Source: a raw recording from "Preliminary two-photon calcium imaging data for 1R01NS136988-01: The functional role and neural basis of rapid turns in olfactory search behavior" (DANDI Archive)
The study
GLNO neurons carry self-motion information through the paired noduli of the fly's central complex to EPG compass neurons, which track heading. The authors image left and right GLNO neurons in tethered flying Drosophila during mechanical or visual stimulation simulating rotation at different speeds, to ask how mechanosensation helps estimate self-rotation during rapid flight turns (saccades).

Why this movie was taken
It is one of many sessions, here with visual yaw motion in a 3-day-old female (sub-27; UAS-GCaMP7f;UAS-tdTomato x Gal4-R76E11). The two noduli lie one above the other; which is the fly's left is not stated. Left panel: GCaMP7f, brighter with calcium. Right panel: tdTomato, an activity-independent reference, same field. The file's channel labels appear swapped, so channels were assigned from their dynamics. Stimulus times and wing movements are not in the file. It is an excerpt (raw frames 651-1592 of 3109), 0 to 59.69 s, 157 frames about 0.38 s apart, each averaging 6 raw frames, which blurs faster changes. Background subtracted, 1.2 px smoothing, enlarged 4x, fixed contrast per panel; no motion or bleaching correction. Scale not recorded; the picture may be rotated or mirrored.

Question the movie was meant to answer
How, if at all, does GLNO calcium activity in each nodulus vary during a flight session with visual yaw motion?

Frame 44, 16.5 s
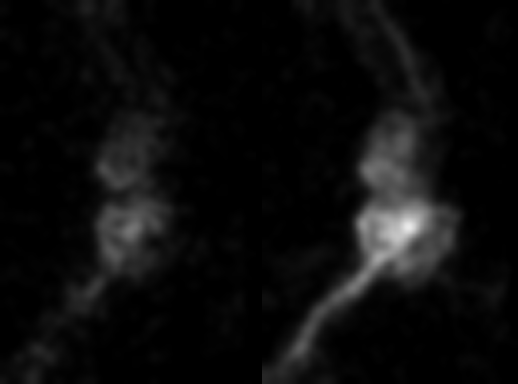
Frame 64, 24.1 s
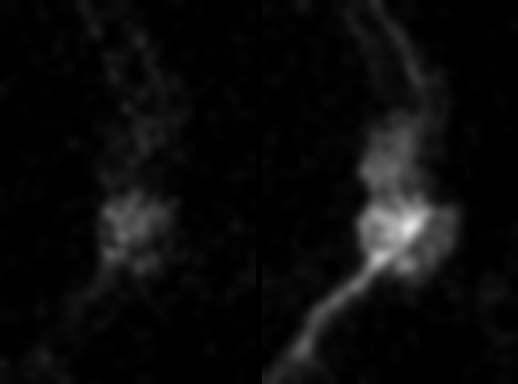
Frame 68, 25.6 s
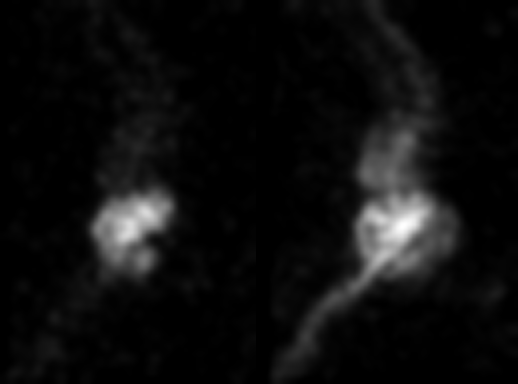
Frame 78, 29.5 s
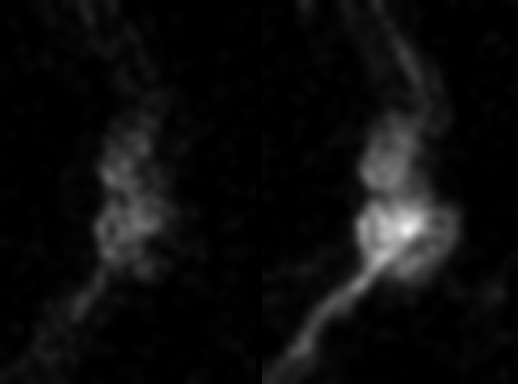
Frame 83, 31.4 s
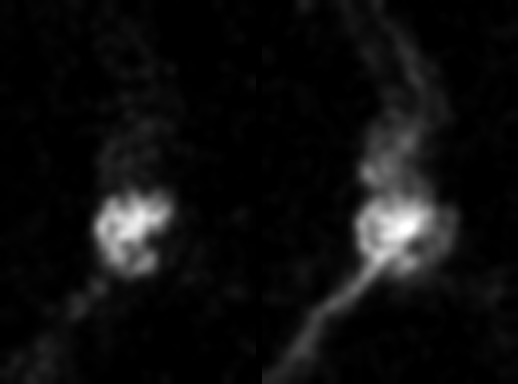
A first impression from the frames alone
Upper recovery seems to follow how fast lower calcium is falling more than how high it is. Seen: the upper arbor is clear at 49.0 s while the lower is still moderately bright after an abrupt fall, and it has returned by 29.5 s after another rapid fall. It stays nearly dark at 24.1 s with the lower held at a moderate level, and is late at 41.3 and 54.3 s, when the lower fades gradually. My notes read this mismatch as evidence for independent input. Inference: a simpler account is that lower calcium lags its drive. In an abrupt fall the drive has already stopped or reversed, so the upper is free; in a slow fall some lower drive remains, so the upper stays suppressed. One signed input could then explain these offset cases without a second independent source, though not the early upper losses before some lower surges.

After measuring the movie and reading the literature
Fall speed barely predicts when partner nodulus recovers
In one flying fly, calcium in the left and right turn-signal inputs to the brain's compass alternated along one bent see-saw path, and how fast one side dimmed added little to predicting when the other returned.

The stimulus and wing signals that would identify the drive are not in the file, so every statement about drive here is inference.

GLNO neurons deliver self-motion signals to the left and right noduli. The first reader saw the upper nodulus sometimes return while the lower was still fairly bright, and sometimes stay dark at similar lower brightness. They proposed that the speed of the lower fall decides this, because lower calcium lags its drive.

The mismatches are real at 5 of 5 named times: with lower 54-77, upper is 17.5, 20 and 24 at 24.1, 41.3 and 54.3 s, but 45 and 49 at 29.5 and 49.0 s. The rate ordering fits 3 of 5. It fails at 41.3 s, where lower fell about as fast as at 29.5 and 32.9 s yet upper was half as bright or less. At 24.1 s lower was creeping up, so nothing was recovering.

A modest rate effect exists in 26 declining mid-level frames (partial r about -0.5), which favours the reader. It adds only 0.02-0.035 to an R2 of 0.70 from level. It is clear in 1 of 5 other movies, borderline in 1 and absent or reversed in 3; over 52 falls, duration predicts nothing (r -0.03). Simulated frame averaging without lag also tends to give negative values.

By the reader's own criterion lag fails: deconvolved lower still predicts clearly more upper activity than seen at 24.1, 41.3 and 54.3 s. But a rectified lower signal could not predict upper even with lag, so lag is not excluded as a contributor.

The reader's broader point, that one signed input may suffice, fares better in this fly. A curve fitted on one half of the movie leaves 3.9% of joint variance unexplained in the other, against 21-39% for shifted traces; the second movie with this subject id gives 2.7%. With the event windows left out of the fit, the dim-upper frames lie within 0.07 of range of the curve without deconvolution. I infer near-zero drive there. Against this, 19 of 157 frames are more than 0.15 off, a straight line already leaves only 8%, and 4 of 4 other flies are looser (11-24%), one no better than chance. Opposed inputs and mutual inhibition cannot be separated here.

Averaging six raw frames could create both-bright switch frames such as 49.0 and 55.1 s, but not the several-frame both-dim state. The red channel follows green in each nodulus, so it is no clean motion control.

No paper is linked. The nearest opened, PMC5440168, shows nodulus flip-flopping with turning in P-EN neurons of walking flies. What remains new is small: GLNO in flight, a bent path in one fly, and a rate rule that largely fails.

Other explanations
1. First reader's lag account, about 15% as the main cause. For: partial r about -0.5 in declines, as in a lag simulation (median -0.54 to -0.57 at tau 0.3-0.5 s); 49.0 s is repaired. Against: deconvolved lower predicts upper hardly better (0.73 at best vs 0.70). Predicted vs observed upper: 41.3 s 0.44-0.49 vs 0.16; 54.3 s 0.36-0.42 vs 0.23; 24.1 s 0.44-0.57 vs 0.12 (the prediction includes previous upper). That meets the reader's refutation criterion. Caveat: if lower is rectified, lower alone could not predict upper even with lag, so lag itself is not excluded. A no-lag simulation with averaging gives median -0.37, wide range, many runs unusable.

2. Partly independent inputs, about 15% in this fly, likelier in others. For: off-curve 16% in 147, 24% in 126; both nodes above half range in 10-11% of frames there. Against: 166 and 165.

3. Mutual inhibition between sides, about 15%. Not separable from opposed inputs here. Against suppression by lower level alone: with lower below 0.2 of range, upper sd is still 0.22 of 0.35 total.

4. Frame averaging. Can explain both-bright frames, not both-dim ones lasting several frames (23.7-24.5 s). Contributory.

5. Motion, focus, bleed-through. Unlikely to give opposite signs at a sharp border, but the reference channel is contaminated.

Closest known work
PMC5440168 (nearest; opened in passages): P-EN neurons in left and right noduli of walking flies in darkness show "flip-flopping", and the difference follows angular velocity (R 0.65, 10 flies). Same: alternation of paired noduli. Differs: P-EN not GLNO, walking not flight; the passages read do not analyse recovery rate or a joint curve. What is left as new: GLNO in flight, the bent joint path with both-dim states in one fly, and the failed rate rule.

PMC9477501 (opened in passages): connectome; GLNO (4 cells) provide input to PEN neurons. Anatomy only.

PMC10175609 (opened in passages): locust CL2 cells with opposite changes for right and left turns; proposes that GLNO/TN inputs might be excited or inhibited by turn direction. No GLNO recordings seen in the passages read.

PMC6283239 (found, not opened): anatomy of nodulus neurons.

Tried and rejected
- Level plus derivatives, blocked cross-validation: gain at most 0.035 in R2 in the main movie.
- Deconvolution of lower, tau 0.1-1.0 s: gain at most 0.03 in the main movie; worse with longer tau in 165, 172 and 135.
- Deconvolving both traces and reconvolving: 0.68-0.79 against 0.68 from level, but it uses previous upper so is not a fair test. The higher figures go in the lag account's favour.
- Fall duration against upper at crossing: not significant in any movie; pooled -0.03.
- Mirror test (lower during upper falls): -0.10 in the main movie, -0.15 to -0.37 elsewhere.
- Simulated positive control: the decline measure detects lag only broadly and goes negative without lag; the all-frame derivative measure is insensitive.
- In-sample curve fit (3.2% off) replaced by held-out halves (3.9%) and events left out, since the first fit could have bent towards the event frames. Under hold-out, 172 worsened from 6% to 14%.
- Comparison with stimulus velocity: impossible, not in the file.

